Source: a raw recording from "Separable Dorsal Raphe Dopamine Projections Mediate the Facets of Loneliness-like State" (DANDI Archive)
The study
The authors image central amygdala neurons in freely moving DAT-Cre mice with a head-mounted one-photon miniature microscope through an implanted GRIN lens. They ask how dorsal raphe dopamine input and 24 h of isolation affect the way these neurons represent social and non-social stimuli.

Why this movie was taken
It is one of many sessions comparing ChrimsonR with control mice, red light on or off, and group housing with isolation. Here, group-housed male C442 (dominant rank) has a red-light session, but its dopamine neurons express only tdTomato, no opsin. Amygdala neurons express GCaMP7f (brighter when active). Left: spatially filtered fluorescence. Right: each pixel minus its 25th percentile in this clip, so brighter means above baseline. An outer ring is the lens rim, which may flicker with motion; dark halos round active cells come from the filter. The clip (0-59.7 s, 200 frames, 0.3 s apart, each averaging 6 raw frames) starts 8.1 min into a 16 min session, by protocol with a juvenile mouse and a new object present. Times of approaches and light pulses are not given; behaviour is not shown. The authors had band-pass filtered and motion-corrected the movie. Scale unknown; bleaching uncorrected.

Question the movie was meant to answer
Does central amygdala activity change during this control session, and if so where and when?

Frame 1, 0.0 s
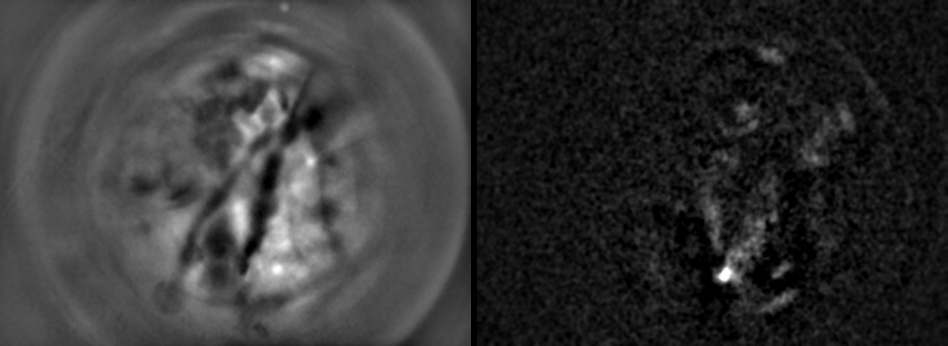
The central amygdala is a mostly GABAergic nucleus whose neurons weigh the salience and valence of stimuli, and other work shows that dopamine neurons of the dorsal raphe send axons into it. Here GCaMP7f reports calcium in the amygdala neurons: when a cell fires a burst, calcium enters through voltage-gated channels and its fluorescence jumps, then decays over roughly a second as calcium is cleared. This mouse's dopamine neurons carry tdTomato without an opsin, so red light should not drive dopamine release. Any activity should therefore reflect ongoing behaviour, such as meeting the juvenile or the object, or spontaneous firing.

At the start, activity is sparse. One compact, probably soma-sized source beside the lower end of the long dark band is well above its baseline, consistent with a single neuron already in a calcium transient, while most of the field sits near baseline. The dark branching bands are probably blood vessels, whose haemoglobin absorbs light. Weak elongated signals along their flanks could be neuropil or out-of-focus cells, but vessel-diameter changes or residual brain motion would also brighten such edges. Fainter patches in the bright tissue across the vessel may be weakly active cells. The steadily bright tissue shows where indicator is strong, not where neurons are firing.

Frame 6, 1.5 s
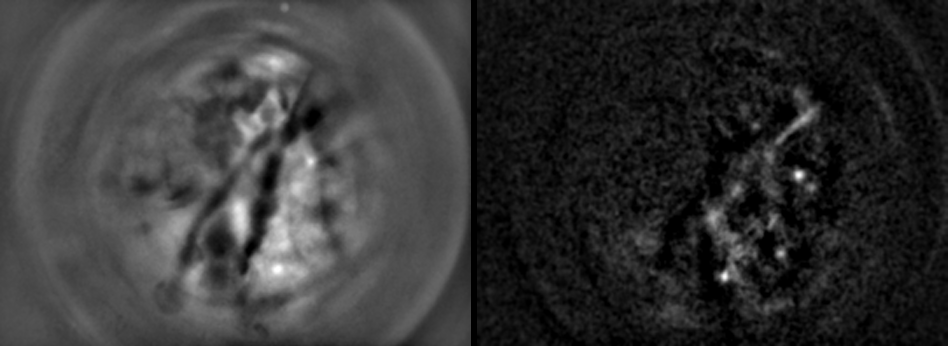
Different amygdala neurons are active at different moments, with no sign of the population rising together. The cell at the lower end of the vessel dims slowly but is still above baseline at 1.5 s. That is slow for a single GCaMP7f transient, so it probably fired a long burst or kept adding spikes. In the bright tissue across the vessel, a second compact source flares at 0.3 s and is mostly gone by 0.9 s, as expected for a short burst. A third, higher on that tissue's outer side, appears at 0.9 s, peaks at 1.2 s and is already dimmer at 1.5 s. Its fast rise and slower fall fit calcium entry followed by clearance. A faint spot lower in the same tissue at 1.5 s may be another cell starting.

The straight streak by the upper vessel appears only at 1.5 s, together with broader edge changes, so brain motion or a vessel shift is likelier than firing. Without behavioural timing, none of these transients can be tied to the juvenile, the object or light.

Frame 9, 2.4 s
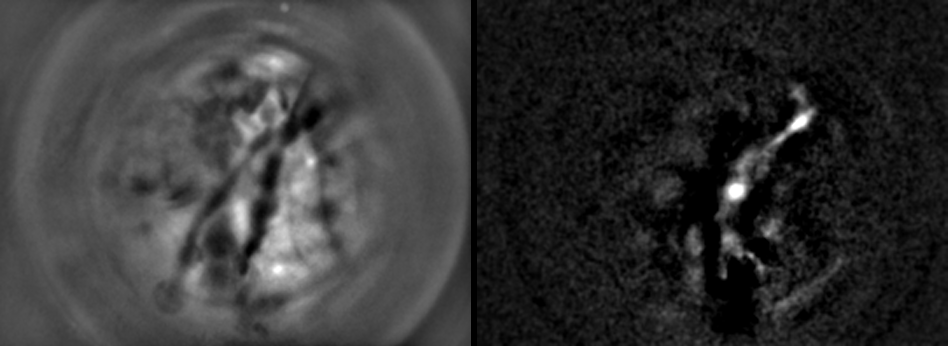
The field is now dominated by a slow, tissue-wide change that comes at least partly from movement at the vessel rather than from firing. The tissue around the main vessel's lower end slides sideways by roughly a fifteenth of a cell's width at 2.4 s as it drops below baseline, and an arc near the lens margin brightens, so a real shift accompanies the darkening.

The streak at the upper vessel strengthens from 1.5 to 2.4 s and joins a band down the dark vessel. A sideways shift alone cannot produce it: the tissue there hardly moves, whereas so strong a streak would need a shift of about half a cell's width. Less blood absorbing light in the vessel, a focus change or an active neurite running along it remain possible.

Within that band, a compact source on the vessel's mid-course climbs from faint at 1.5 s to very bright by 2.1 s and stays so. A neuron firing a sustained burst is possible, but its alignment with the vessel leaves vascular brightening as likely.

The outer-side cell's transient continues to fade, consistent with calcium clearance. The faint lower spot fades rather than growing, so it was not the start of a large transient. The first cell is lost by 2.4 s, partly because its surroundings darken.

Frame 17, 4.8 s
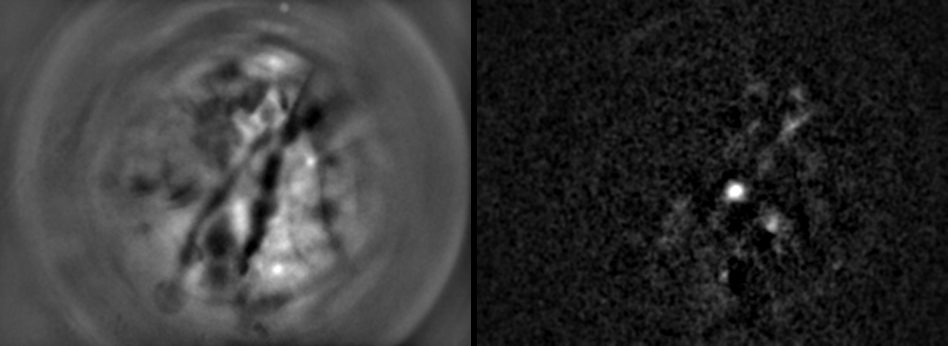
The compact source on the vessel's mid-course now looks like a single neuron in a prolonged burst. It stays round and fixed while the band around it fades from about 2.7 s and is nearly gone by 4.5 s. This corrects my earlier view that vascular brightening was as likely. Its fluorescence peaks at about 3.0 s and then slips slowly, to about 70% of the peak by 4.8 s. The outer-side cell's burst at 1.2 s halved in about half a second, so this cell probably keeps firing at a falling rate, with calcium entry only partly offsetting clearance. The baseline-subtracted display is at its ceiling here and hides this decline, which the filtered fluorescence shows.

The vessel streak, the lens-margin arc and much of the darkened tissue recover together over about 2 s, as expected if the brain settled back into position or focus.

In the bright tissue across the vessel, a fainter patch becomes clearer and more compact by 4.5 s. It may be a second active neuron, but its changing shape beside a dark patch leaves residual movement possible. Activity remains sparse, without a population-wide rise.

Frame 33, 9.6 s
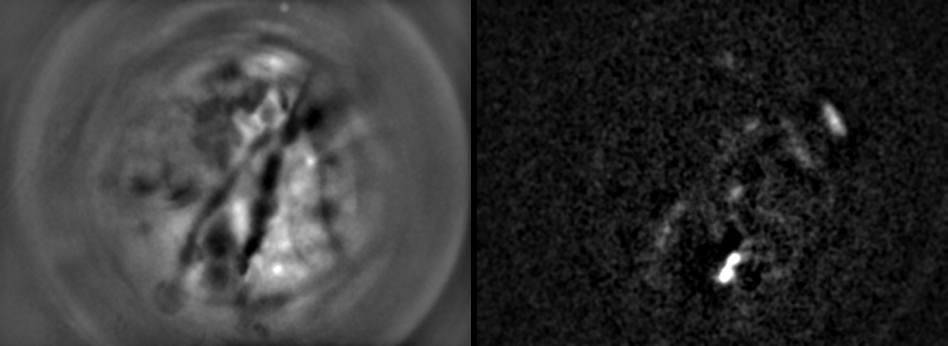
Central amygdala activity is passing between small sets of neurons rather than rising together. The vessel's mid-course cell keeps declining in place, to about half its peak by 6.7 s and a quarter by 9.6 s. That is far slower than other bursts in this field, so its firing probably tapered off rather than stopping abruptly.

Meanwhile other neurons fire briefly. A source at the apex of the branched tissue flares at 5.1 s and is nearly gone by 6.0 s. One in the uppermost bright tissue peaks at 5.7 s and fades over several seconds. Across the vessel, a compact source peaks at 6.0 s, and another lower in that tissue peaks at 6.6 s as the first fades. Each rises within one or two frames and decays in place, as calcium entry and clearance predict; patches higher in that tissue stay too weak to judge.

Two touching sources at the vessel's lower end appear by 8.7 s. The upper peaks at 9.0 s and is already dimming at 9.6 s while the lower still rises. The lower lies where the first cell was active, so that neuron is probably firing again beside a neighbour; one cell with a proximal dendrite fits less well.

The elongated outer source flares at 6.3 s and again at 9.6 s. It is stretched along the lens's circumference, as off-axis blur would stretch a neuron, so firing is likelier than movement.

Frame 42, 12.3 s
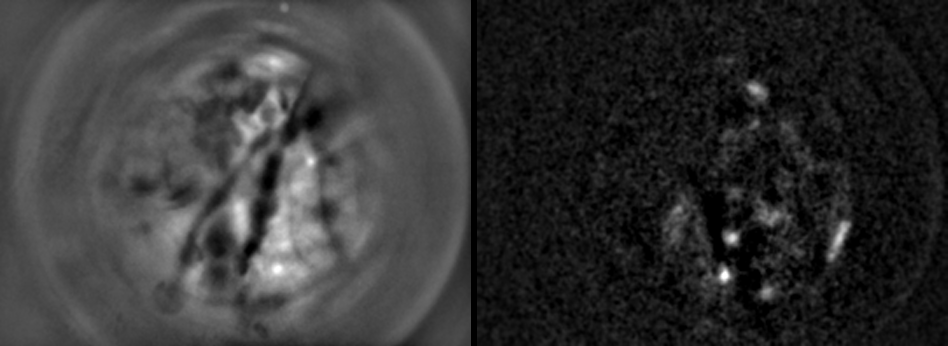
Activity at the vessel's lower end splits into sources with different time courses. Of the touching pair, the upper member keeps falling and is nearly gone by 11.1 s. The lower peaks at 9.9 s and declines gradually, to a little under half by 12.3 s. Having peaked at different times and decayed at different rates, they are probably two neurons, the lower one firing for longer; one cell whose dendrite clears calcium faster than its soma is less likely.

Just above them, a round source emerges at 11.4 s and brightens through 12.3 s, probably another neuron raising its firing. It lies where the pair's dark halo was, so the halo's retreat may have helped reveal it. A source at the apex of the branched tissue appears at 12.3 s, just where one flared at 5.1 s, probably the same neuron starting again.

Across the vessel, a diffuse patch strengthens among dark gaps, leaving weak firing or movement possible. Below the main vessel's end, an elongated source rises by 11.7 s and is already fading at 12.0 s. A second, at the outer side, appears at 11.7 s and is near its peak at 12.3 s. Both are stretched along the lens's circumference, as off-axis neurons would be, so brief bursts are likelier than movement. The long arc along the thinner vessel lasts only around 10.8 s; tissue or vessel movement explains it better.

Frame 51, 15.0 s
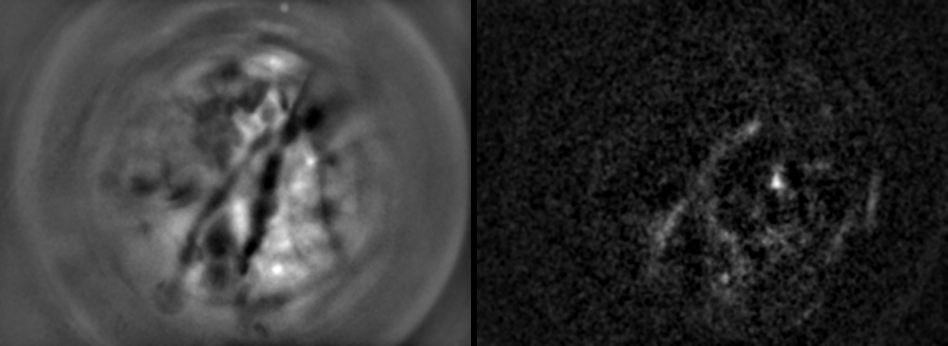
Firing passes from the cells at the vessel's lower end to neurons in the bright tissue across it. The lowest cell keeps declining and is only a faint spot from 13.8 s. The round source above it peaks at 12.9 s, then fades into its surroundings by 15.0 s. It kept its place and shape as the dark gaps beside it filled in, so a separate neuron with slowing firing now looks likelier than a source revealed by the retreating halo. The source at the apex of the branched tissue peaks at 12.6 s and is weak by 13.2 s, fitting a short burst.

Across the vessel, an outer source flares at 12.9 s and again at 14.4 s, as two short bursts from one cell would. A cell lower in the tissue is brief around 14.4 s. A compact source is strong at 15.0 s, one to two cell widths below one seen at 14.4 s, so it is probably a neighbour rather than the same cell shifted.

Near the lower lens margin, a narrow source appears at 12.9 s and fades over about 1 s, while the outer elongated source also decays. Both run along the lens's circumference, as off-axis neurons would.

The arc along the thinner vessel returns, again favouring vessel or tissue movement.

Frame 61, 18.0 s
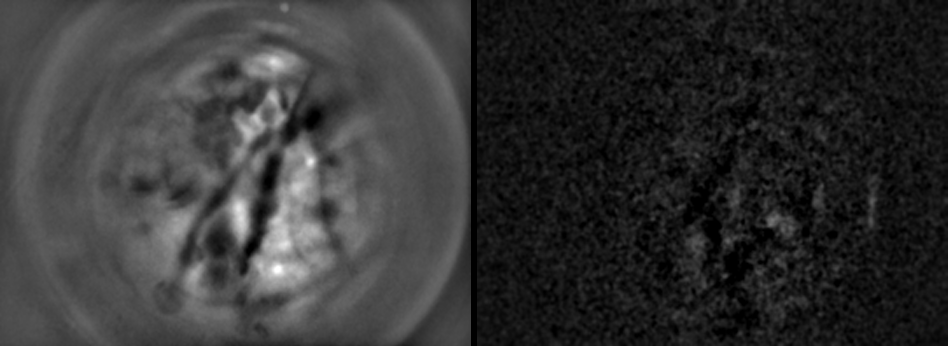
Central amygdala firing falls to a lull, with no neuron strongly active by 16.5 s. The compact source across the vessel drops sharply between 15.0 and 15.6 s and is lost by 16.5 s. This fits a short burst ending as calcium is cleared, although a small focus shift could have hastened the fall. The faint spot at the vessel's lower end persists to 15.9 s, then disappears together with the arc along the thinner vessel, so movement may have contributed to its brightness as well as weak firing.

The arc's course then falls below baseline at 17.4-18.0 s. That reversal strengthens the case for vessel or tissue displacement, or a change in blood absorption, over firing neuropil.

Across the vessel, a brief outer source at 17.1 s and a broader patch at 17.4 s could be weak transients. The patch changes shape beside a dark gap and dims by 18.0 s, so movement remains at least as likely.

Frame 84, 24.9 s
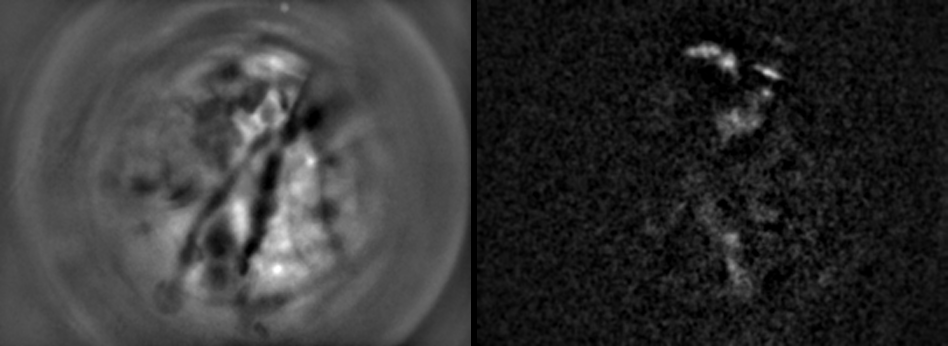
Central amygdala firing stays low until about 21 s and is then broken by one clear burst. Across the main vessel, a compact source leaps from faint to its peak within one frame at 21.9 s, halves by 22.5 s and is nearly lost by 22.8 s. That fast rise and slower fall in place fit calcium entry and clearance in a single neuron.

Near-parallel streaks appear in the uppermost tissue by 21.3 s. The first pair peaks near then and decays over about 3 s, while one below it and one beside them climb until 24.9 s. All stay fixed and run along the lens's circumference, as off-axis blur would stretch active cells. The tissue around them moves by only a few hundredths of a cell's width, far less than such brightening would need, so sideways displacement is unlikely. Sustained firing is plausible for the slow climbers, although a focus change remains possible.

A broader patch in the branched bright tissue beside the upper vessel grows from 22.5 to 24.9 s, perhaps active neuropil or out-of-focus cells.

At the main vessel's lower end, the darkened tissue recovers, a band brightens briefly at 20.4 s, and a compact spot with a tail appears at 24.9 s, either vessel change or a neuron starting to fire.

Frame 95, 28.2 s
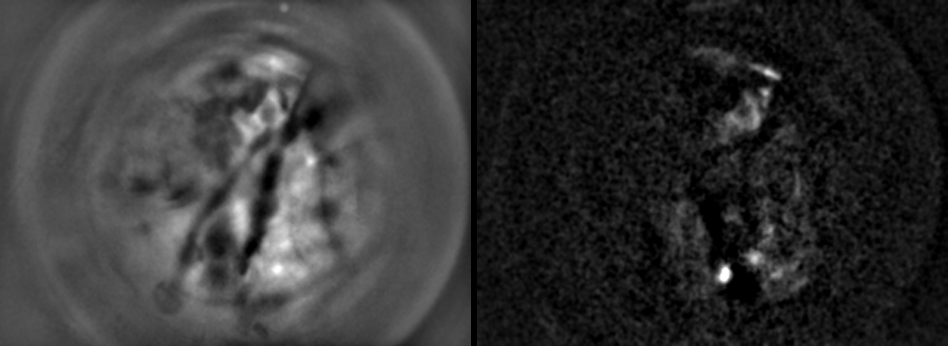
Two neurons at the main vessel's lower end probably begin firing, ending the quiet spell there. Weak at 26.4 s, both compact sources are bright by 27.0 s. The one beside the vessel peaks at about 27.6 s and stays very bright through 28.2 s, suggesting continued firing, while its partner in the bright tissue is strong at 27.6 s and then dims, as after a shorter burst. Their different declines favour two cells; the thin link between them at 27.0-27.6 s could be a neurite or overlapping blur. Two weaker patches above them fade by 28.2 s, possibly minor transients.

Just before this, bands along both vessels build to 26.1 s and vanish within 0.3 s, too fast for typical GCaMP7f decay, so movement or vessel change is likelier. The spot with a tail at 24.9 s probably belonged to that change. A compact outer source peaks at 25.2 s and fades within about 1 s while the bands are still building, so a short burst is likelier there; one at 26.1 s is too brief to separate from the bands.

The uppermost streaks and the branched-tissue patch outlast that reset, so they need a separate cause. They hold their places within a small fraction of a cell's width, so sustained firing or a lasting focus change fits better than sideways displacement.

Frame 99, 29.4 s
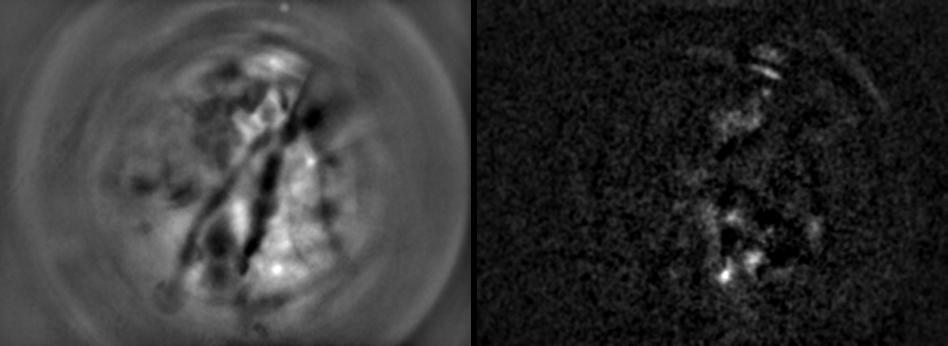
The neuron beside the main vessel's lower end winds down while its partner probably fires again. The first cell declines steadily, to about half its peak by 29.4 s, but remains well above baseline. Calcium entry is therefore probably no longer keeping pace with clearance. The partner fades to a weak patch by 28.8 s, then brightens at 29.1-29.4 s. Opposite trends in the two sources strengthen the two-cell reading.

Higher along the vessel, a compact source stands out at 29.1 s and is slightly weaker at 29.4 s, as a short burst would be. It lies close to the round source active at about 13 s, though not exactly on it. Another at the outer side of the bright tissue does the same. Dark gaps and a faint lens-margin arc appear with them, however, so movement may cause these and some of the partner's recovery.

The branched-tissue patch fades gradually and breaks up, while the uppermost streak declines only slightly in place and gains a parallel line. Their different courses argue against one displacement moving both. Waning activity in the patch and continued firing in an off-axis cell are plausible, with a slow focus change still possible.

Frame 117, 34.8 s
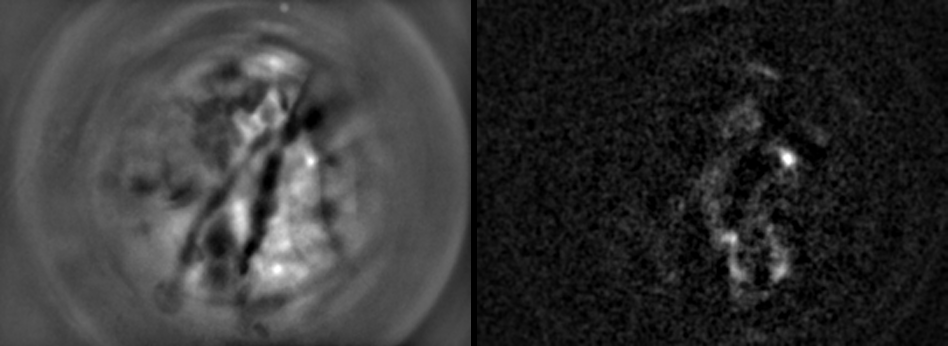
Firing moves from the two neurons at the main vessel's lower end to the bright tissue across it. The lower pair dims over the same period, weak by 31.2 s and almost lost by 32.1 s, so both cells probably tapered off as calcium was cleared.

At 32.4 s a round source in the middle of that bright tissue leaps to full brightness within one frame, holds at 32.7 s, halves by 33.0-33.3 s and is almost gone by 33.9 s. A single neuron firing a short, strong burst explains this well. It lies where a source flared at 0.3 s, so the same neuron has probably fired twice.

Next, activity reaches the tissue's upper tip. A source on its inner side appears at 32.7 s and fades by 33.6 s, while the touching tip source rises from 33.0 s, peaks at 33.6-33.9 s and remains strong at 34.8 s. Their staggered onsets favour a briefly active neuron beside one in a sustained burst over a soma with a neurite. The tip cell sits on a steadily bright spot, where movement could contribute, but its strength favours firing.

At 34.8 s curved bands strengthen around the vessel's lower end, favouring vessel change or movement, although a cell could lie within them. The uppermost streak fades gradually.

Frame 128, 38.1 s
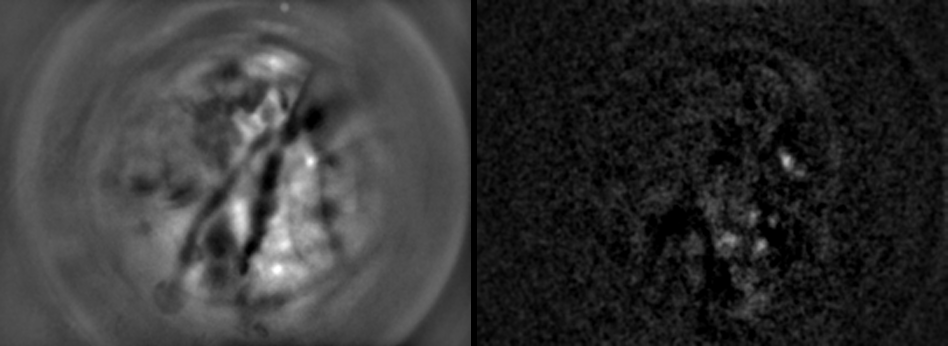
Two more neurons in the bright tissue across the main vessel probably fire in overlapping bursts as the upper-tip cell winds down. That cell stays bright through 36.0 s, then weakens slowly, still near half its peak at 38.1 s. A source touching its outer side appears at 36.3 s, outshines it from 36.6 s and is almost lost by 38.1 s. It lies where the outer-side cell fired at 1.2 s, and on the opposite side from the tip cell's brief companion at 33 s, so it is probably that outer-side neuron firing again.

Lower in the tissue, a round source absent at 36.0 s is bright at 36.6 s, peaks at 36.9 s and fades in place to a weak spot by 38.1 s. Rapid calcium entry followed by clearance explains this well.

Beside the vessel's lower end, a compact spot rises to 35.7 s and falls by 37 s while the bands around it reshape. It sits where the round source fired at about 13 s, so a modest burst from that neuron is likely. The short-lived elongated source below peaks at 35.4 s and fades over about 1 s, in the same place as at 11.7 s; an off-axis neuron fits it better than displacement, which still suits the bands.

By 38.1 s tissue around the thinner vessel drops below baseline, so movement may have hastened the final dimming.

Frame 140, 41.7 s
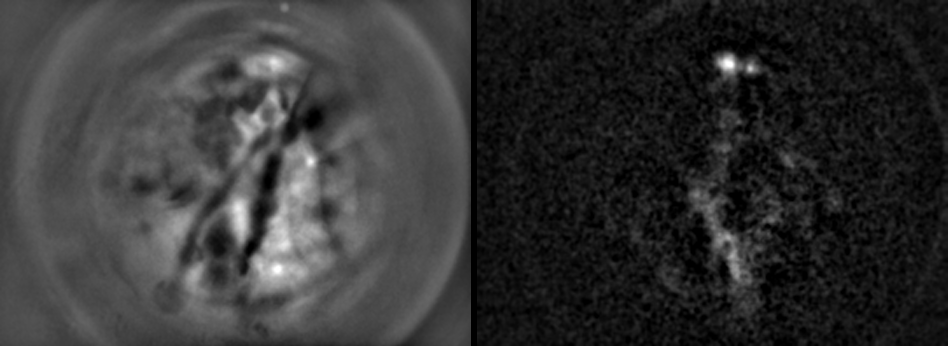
Firing moves from a neuron at the main vessel's lower end to the uppermost bright tissue. The compact spot beside the vessel, weak at 38.1 s, is bright again from 39.3 to 40.5 s, then weakens and merges into a band along the vessel by 41.7 s. A second rise and fall in the same place strengthens the case for a neuron there.

In the uppermost tissue, one compact source appears by 40.5 s and strengthens to about 41.4 s. Its neighbour, faint until then, becomes very bright at 41.7 s as the first begins to dim. The neighbour lies where a source fired at 5.7 s, so two neurons bursting in succession would explain this best, though a sideways shift could contribute.

The upper-tip cell lingers, fading over about 3 s, so it probably kept firing weakly. The vessel band lengthens toward the branched tissue as the darkened tissue recovers, favouring movement or vessel change. A diffuse patch across the vessel comes and goes around 40.5 s, perhaps neuropil or out-of-focus firing.

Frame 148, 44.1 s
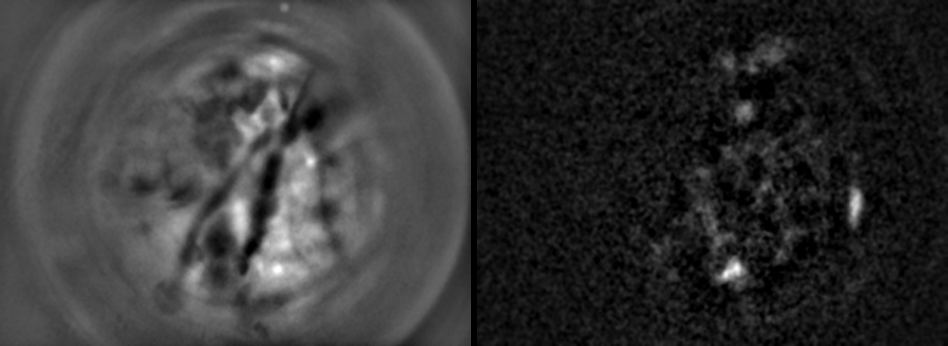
Firing passes from the uppermost pair of neurons back to the main vessel's lower end. The upper sources fade in place over about 2 s and remain as separate weak spots at 43.8 s. This favours two cells tapering off over the sideways shift I left open. By 44.1 s a diffuse patch blurs one of them, so movement may contribute there.

Where the lower pair fired before, a two-lobed source absent at 42.0 s is very bright by 42.6 s, stays so through 43.2 s, then dims but is still strong at 44.1 s. It intensifies as the vessel band dissolves, so a strong burst with continuing calcium entry fits better than vessel change. The lobes could be two touching neurons, or a soma with its dendrite.

An elongated outer source appears by 43.8 s and persists. With few other streaks, a neuron stretched by the lens's off-axis blur is plausible, though local displacement remains possible. A compact source in the branched tissue at 44.1 s is too recent to judge.

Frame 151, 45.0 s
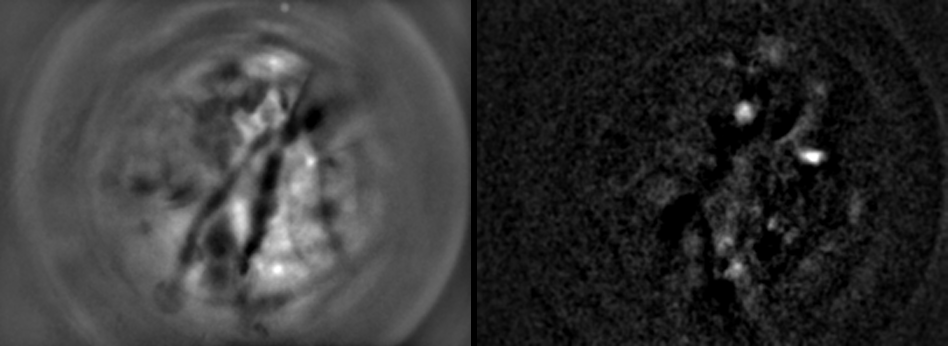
Firing moves from the neuron or pair at the main vessel's lower end to the branched tissue and then the outer side of the tissue across the vessel. The branched-tissue source, weak at 44.1 s, brightens by 44.4 s, peaks around 44.7 s and is only slightly dimmer at 45.0 s. It stays round and fixed while its surroundings darken, so a neuron in a burst is now the best reading.

The two-lobed source declines unevenly: one lobe thins to a tail by 44.7 s while the other keeps a compact core, which still allows two cells or a soma with a dendrite. The elongated outer source fades over about 1 s, fitting calcium clearance.

Just outside the upper tip, a very bright source appears only at 45.0 s. A strong burst could rise this fast, but a curved edge appears nearby, and tissue beside the thinner vessel has fallen below baseline with faint lens-margin arcs, so movement may contribute. A brief source lower in that tissue at 44.4 s remains similarly uncertain.

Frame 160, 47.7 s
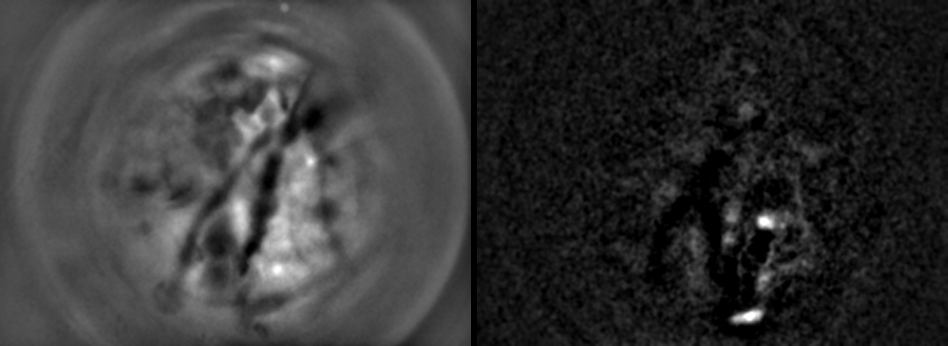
Firing passes from the upper field to the lower, but renewed movement makes the latest events harder to read. The neuron outside the upper tip stays very bright through 45.6 s, then fades in place to a weak spot by 46.8 s. The nearby curved edge and lens-margin arcs vanish sooner, so a burst followed by calcium clearance now looks likelier than movement. The branched-tissue cell declines similarly.

Beside the main vessel's lower end, the two-lobed source's remnant fades as a compact source just above it brightens, peaking around 45.9-46.2 s and dimming by 47.4 s. Probably this is a separate neuron firing a modest burst.

An elongated source below the vessel's end, absent at 46.2 s, is very bright from 46.8 s. A neuron blurred off-axis could be firing, but branching streaks and renewed darkening along the thinner vessel appear with it, so displacement may contribute. Across the vessel, a faint patch becomes compact and bright at 47.7 s, perhaps another burst starting, though it borders a shifting dark gap.

